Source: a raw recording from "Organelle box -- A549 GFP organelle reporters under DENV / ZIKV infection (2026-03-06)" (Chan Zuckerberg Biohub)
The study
Live A549 human lung adenocarcinoma cells, each well carrying one GFP-tagged organelle marker, are imaged in 3D every 6 h on a spinning-disk confocal in two uninfected wells, a dengue-infected well and a Zika-infected well.

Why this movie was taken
It is one field of many in a systematic collection, not chosen for what it shows, so it may be uneventful. It is from dengue well C2 (9 fields with this marker; fields of one well may overlap and are not independent replicates). Left panel: GFP-tagged TOMM70, marking the mitochondrial outer membrane, as a maximum projection that may not span the cells' whole depth. Right panel: label-free phase of the same field, one plane, reconstructed from brightfield. Only 4 frames, at 0, 6, 12 and 18 h after the first; filming began a few hours after virus was added (exact delay and dose not given). 0.353 µm per pixel. GFP is reduced in size, with fixed contrast and gamma 0.7; the brightest parts can saturate. No correction for bleaching, drift or focus was added. No channel reports which cells are infected, and cells can move, divide or detach unseen between frames.

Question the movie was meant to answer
Do the distribution, shape or brightness of the mitochondrial marker, or the cells' number and form, change over 18 h in a dengue-infected well, and does any change differ from uninfected or Zika-infected wells?

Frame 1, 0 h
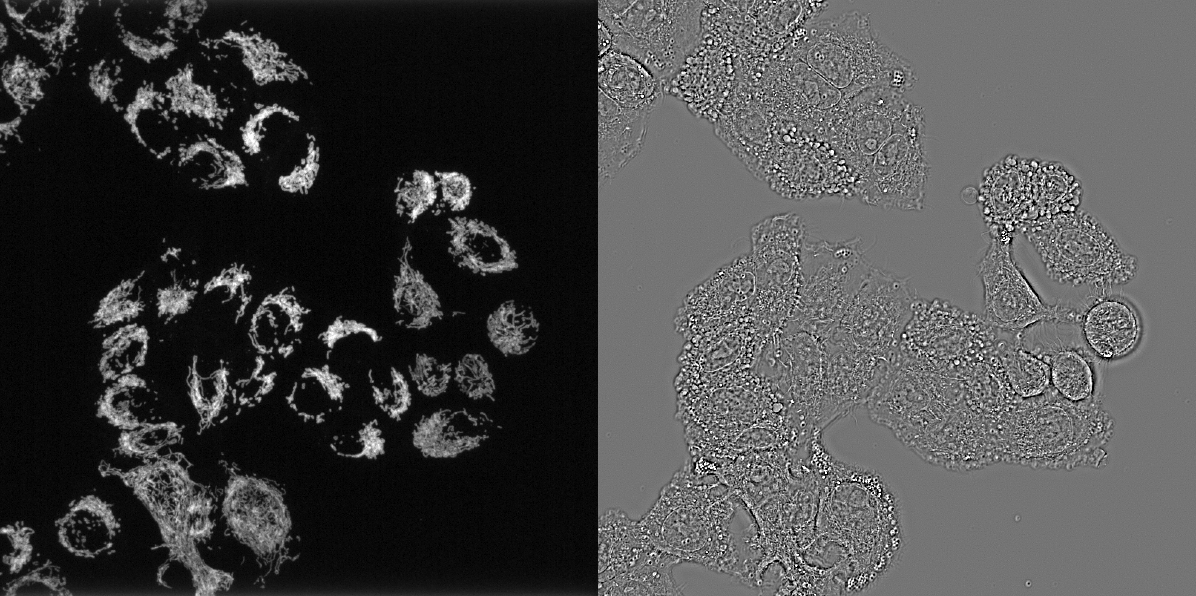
These A549 cells form flat epithelial islands with bare substrate between them, and each cell's mitochondria are outlined by TOMM70, an outer-membrane receptor that accepts chaperone-bound precursor proteins for import. Mitochondria normally balance fusion against fission and move along microtubules, so their shape and position reflect metabolism, stress and the cell cycle. Their outer membrane also carries MAVS, the adaptor for RNA-virus sensing, and TOMM70 has been linked to that signalling. Dengue replicates on ER membranes, which contact mitochondria; in other work it has been reported both to elongate mitochondria and to cleave mitofusins. The series asks whether any such remodelling, or cell loss, emerges over 18 h.

At this early stage, most cells keep organised networks: tubules and short rods gather around the nucleus, often as a crescent on one side, while a few spread cells hold long filaments reaching outward. Network form and brightness already vary between neighbours, so this is the baseline against which change must be judged. One rounded cell with mitochondria dispersed throughout is probably in mitosis, and two small, dim neighbours are probably recent daughters. Several cells are packed with refractile granules, possibly lipid droplets or vacuoles. None of this identifies infected cells.

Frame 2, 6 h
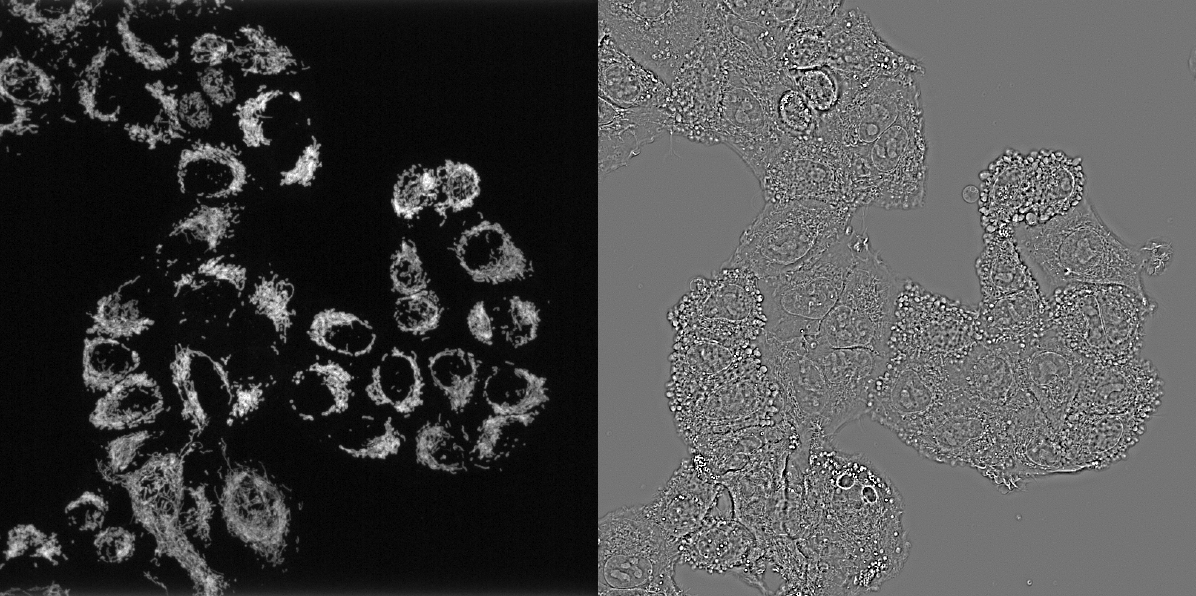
The culture is proliferating and spreading, with no sign of cell loss. The round cell with dispersed mitochondria has been replaced by an adjoining pair, which supports the mitotic reading, and the two dim neighbours have probably spread into the flat island. Other cells have probably divided unseen: two small cells now lie where one spindle-shaped cell stood beside the round one, two occupy the place of the broad cell below the dim pair, and a flat lower-left cell with a mitochondrial ring has given way to two small ones. In the upper island, two small round-edged cells with dim, evenly spread mitochondria are probably fresh daughters. Cells have also spread or migrated into the gap, joining the upper and central islands, probably by lamellipodial crawling.

Mitochondria remain tubular, with crescents or fuller rings around nuclei, and the large lower cells keep their long filaments. Thinly spread central cells already hold more scattered short pieces, but there is no field-wide fragmentation, collapse or dimming. Refractile granules have shifted between cells more than increased: the newly settled right-edge cells are now granular, while some upper-island cells have become smoother. One lower cell has gained large vacuole-like bodies. Lipid storage, endolysosomal swelling or stress could explain these; infection is possible but not shown.

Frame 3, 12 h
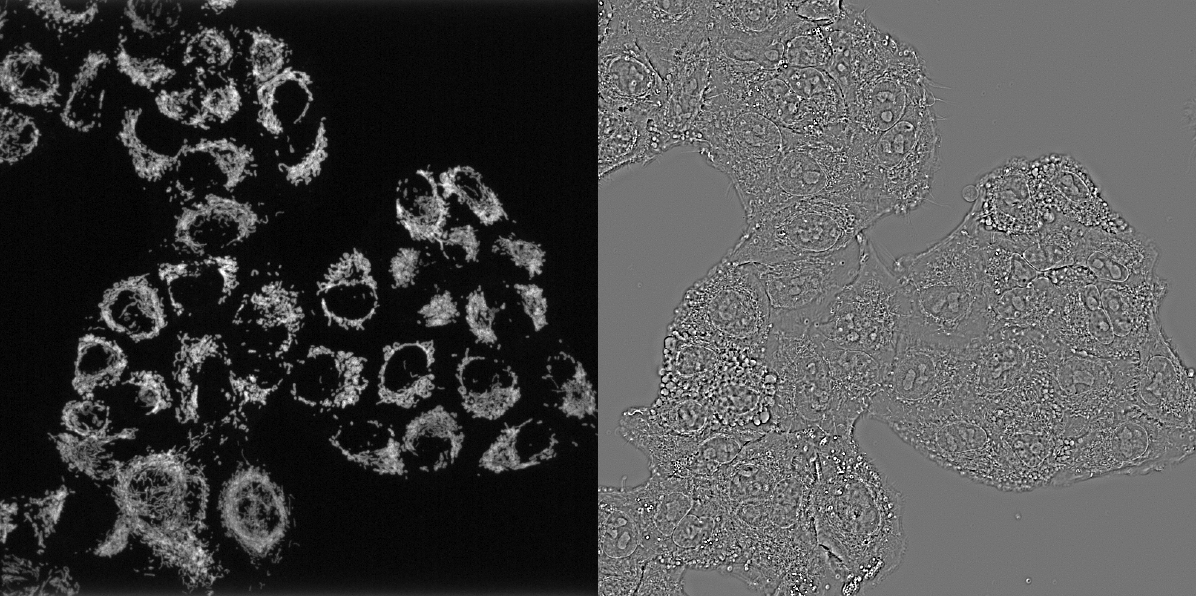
Cells are flattening as the islands merge, and their mitochondria open out with them. A heavily granular cell at the junction of the central and right-hand islands has spread into a thin sheet, lost most of its refractile granules, and changed from a compact perinuclear network to a ring with a cap of curled tubules. Curled or looped tubules also appear in some neighbours, and the thin central cells hold more short, scattered pieces (about 15% of mitochondrial length, against 9% at 6 h). Tubules have not thickened overall, and the large lower cells stay filamentous, so general swelling is unlikely. In other work, ring-shaped mitochondria accompany oxidative stress or loss of membrane potential (PMC5762872), but flattening, altered fission and fusion, culture stress, imaging stress or infection could each contribute here.

The culture still looks viable. The right-hand island has extended broad, thin edges, and small separate mitochondrial clusters beside extra nuclei suggest at least one further division there. The round-edged upper pair has flattened into the sheet. Granules have become less prominent across the right-hand island, and the lower cell's large vacuoles are no longer evident, which weakens the idea that they marked progressive damage; two or three left-edge cells instead carry larger refractile bodies. TOMM70 shows no general loss or perinuclear collapse.

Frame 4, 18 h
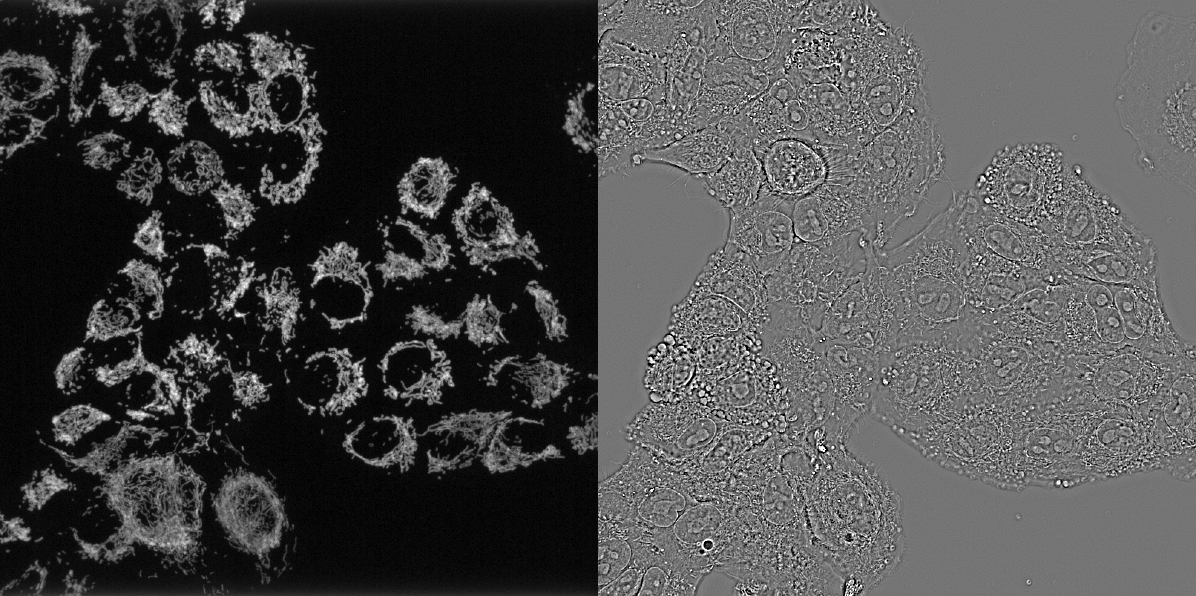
The culture is still dividing, while the mitochondrial remodelling stays patchy. In the upper island one cell has rounded up with separate tubules dispersed throughout it, probably entering or passing through mitosis; its dim TOMM70 may partly reflect height beyond the projection. Beside it, a cell that held a thick crescent has been replaced by two smaller cells with dim, dispersed tubules, one with a drawn-out process on bare substrate: probably new daughters. Just below, a large cell with a perinuclear ring has apparently given way to two adjoining cells, each with a compact mitochondrial cluster, and a left-edge cell also seems to have become two. A broad, thin-edged cell has moved further into the field across bare substrate.

Mitochondria in different cells are moving in different directions. The flattened cell with a cap of curled tubules now has a finer, branched cap, and several lower cells of the right-hand island have drawn out longer tubules, but thin central cells still hold many scattered pieces and an upper-island crescent has loosened into short curls. This suits local fission–fusion and spreading better than one field-wide response. Left-edge cells remain heavily vesiculated, and the large lower cells keep long filaments, the elongated one having apparently drawn in its extension. There is no obvious collapse, TOMM70 loss or widespread death, but which cells are infected remains unknown.

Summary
A549 cells keep mitochondria as networks reshaped by fusion, fission and transport along microtubules, then share them between daughters at division. At 0 h, TOMM70 outlined tubules and rods, mostly in crescents beside nuclei, while large lower cells held long filaments. By 6 h a rounded cell with dispersed mitochondria had become an adjoining pair, probably after mitosis; at least three other single cells had apparently been replaced by two; and cells had bridged the gap between the upper and central islands. By 12 h the right-hand island had flattened, and one granular cell spread thin, lost most of its granules and opened its compact mitochondria into a ring with curled tubules. Thin central cells held more short pieces. At 18 h the curled cell had a finer network and some right-hand cells had longer tubules, but central pieces persisted and an upper crescent had loosened. Another rounded cell and several new pairs suggested continuing division. Large cells kept filaments, and no widespread death appeared.

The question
The movie answers this partly. Cell number appeared to rise through repeated divisions, and cell cover grew steadily from about 57% to 74% of the field. Mitochondria remained mainly perinuclear, with no field-wide collapse, thickening or obvious TOMM70 loss. Short, isolated pieces rose in the thin central cells (about 4% of mitochondrial length at 0 h, 15% at 12 h, 12% at 18 h) but only from 5.5% to 7% across the field. Three uninfected fields from the same experiment ranged from 5% to 8%, and one also contained curled, looped mitochondria, so neither feature points to dengue. Pieces were commoner in one Zika field (8% rising to 12%), but they were already common at the start and one field cannot establish a difference. Modest brightness changes cannot be judged, because bleaching and cell height are uncontrolled. Without an infection marker, absence of an effect cannot be claimed.

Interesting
1. Refractile bodies cleared from a flattening cell and lessened across the right-hand island (6 to 12 h), but enlarged in some left-edge cells. They could be lipid droplets being consumed, or endolysosomal swelling resolving; the loss is fairly certain, the identity unknown. Lipid and lysosome dyes, with an infection stain, would test this.

2. Two large lower cells appear to keep unusually dense, long filaments while neighbours divide. They may be polyploid, senescent or arrested with favoured fusion. Persistence is fairly certain, the cause speculative, and divisions could be missed between frames. Frequent imaging, DNA content and senescence assays would help.

3. The clearest curled network arose in a cell that was flattening, and became finer by 18 h. Spreading may simply unpack a crowded network and make its loops visible, or stress may have curled it reversibly; six-hour gaps cannot separate these. Imaging every few minutes with a membrane-potential dye, in control and dengue wells, followed by dengue-antigen staining, would test both ideas and any infection link.

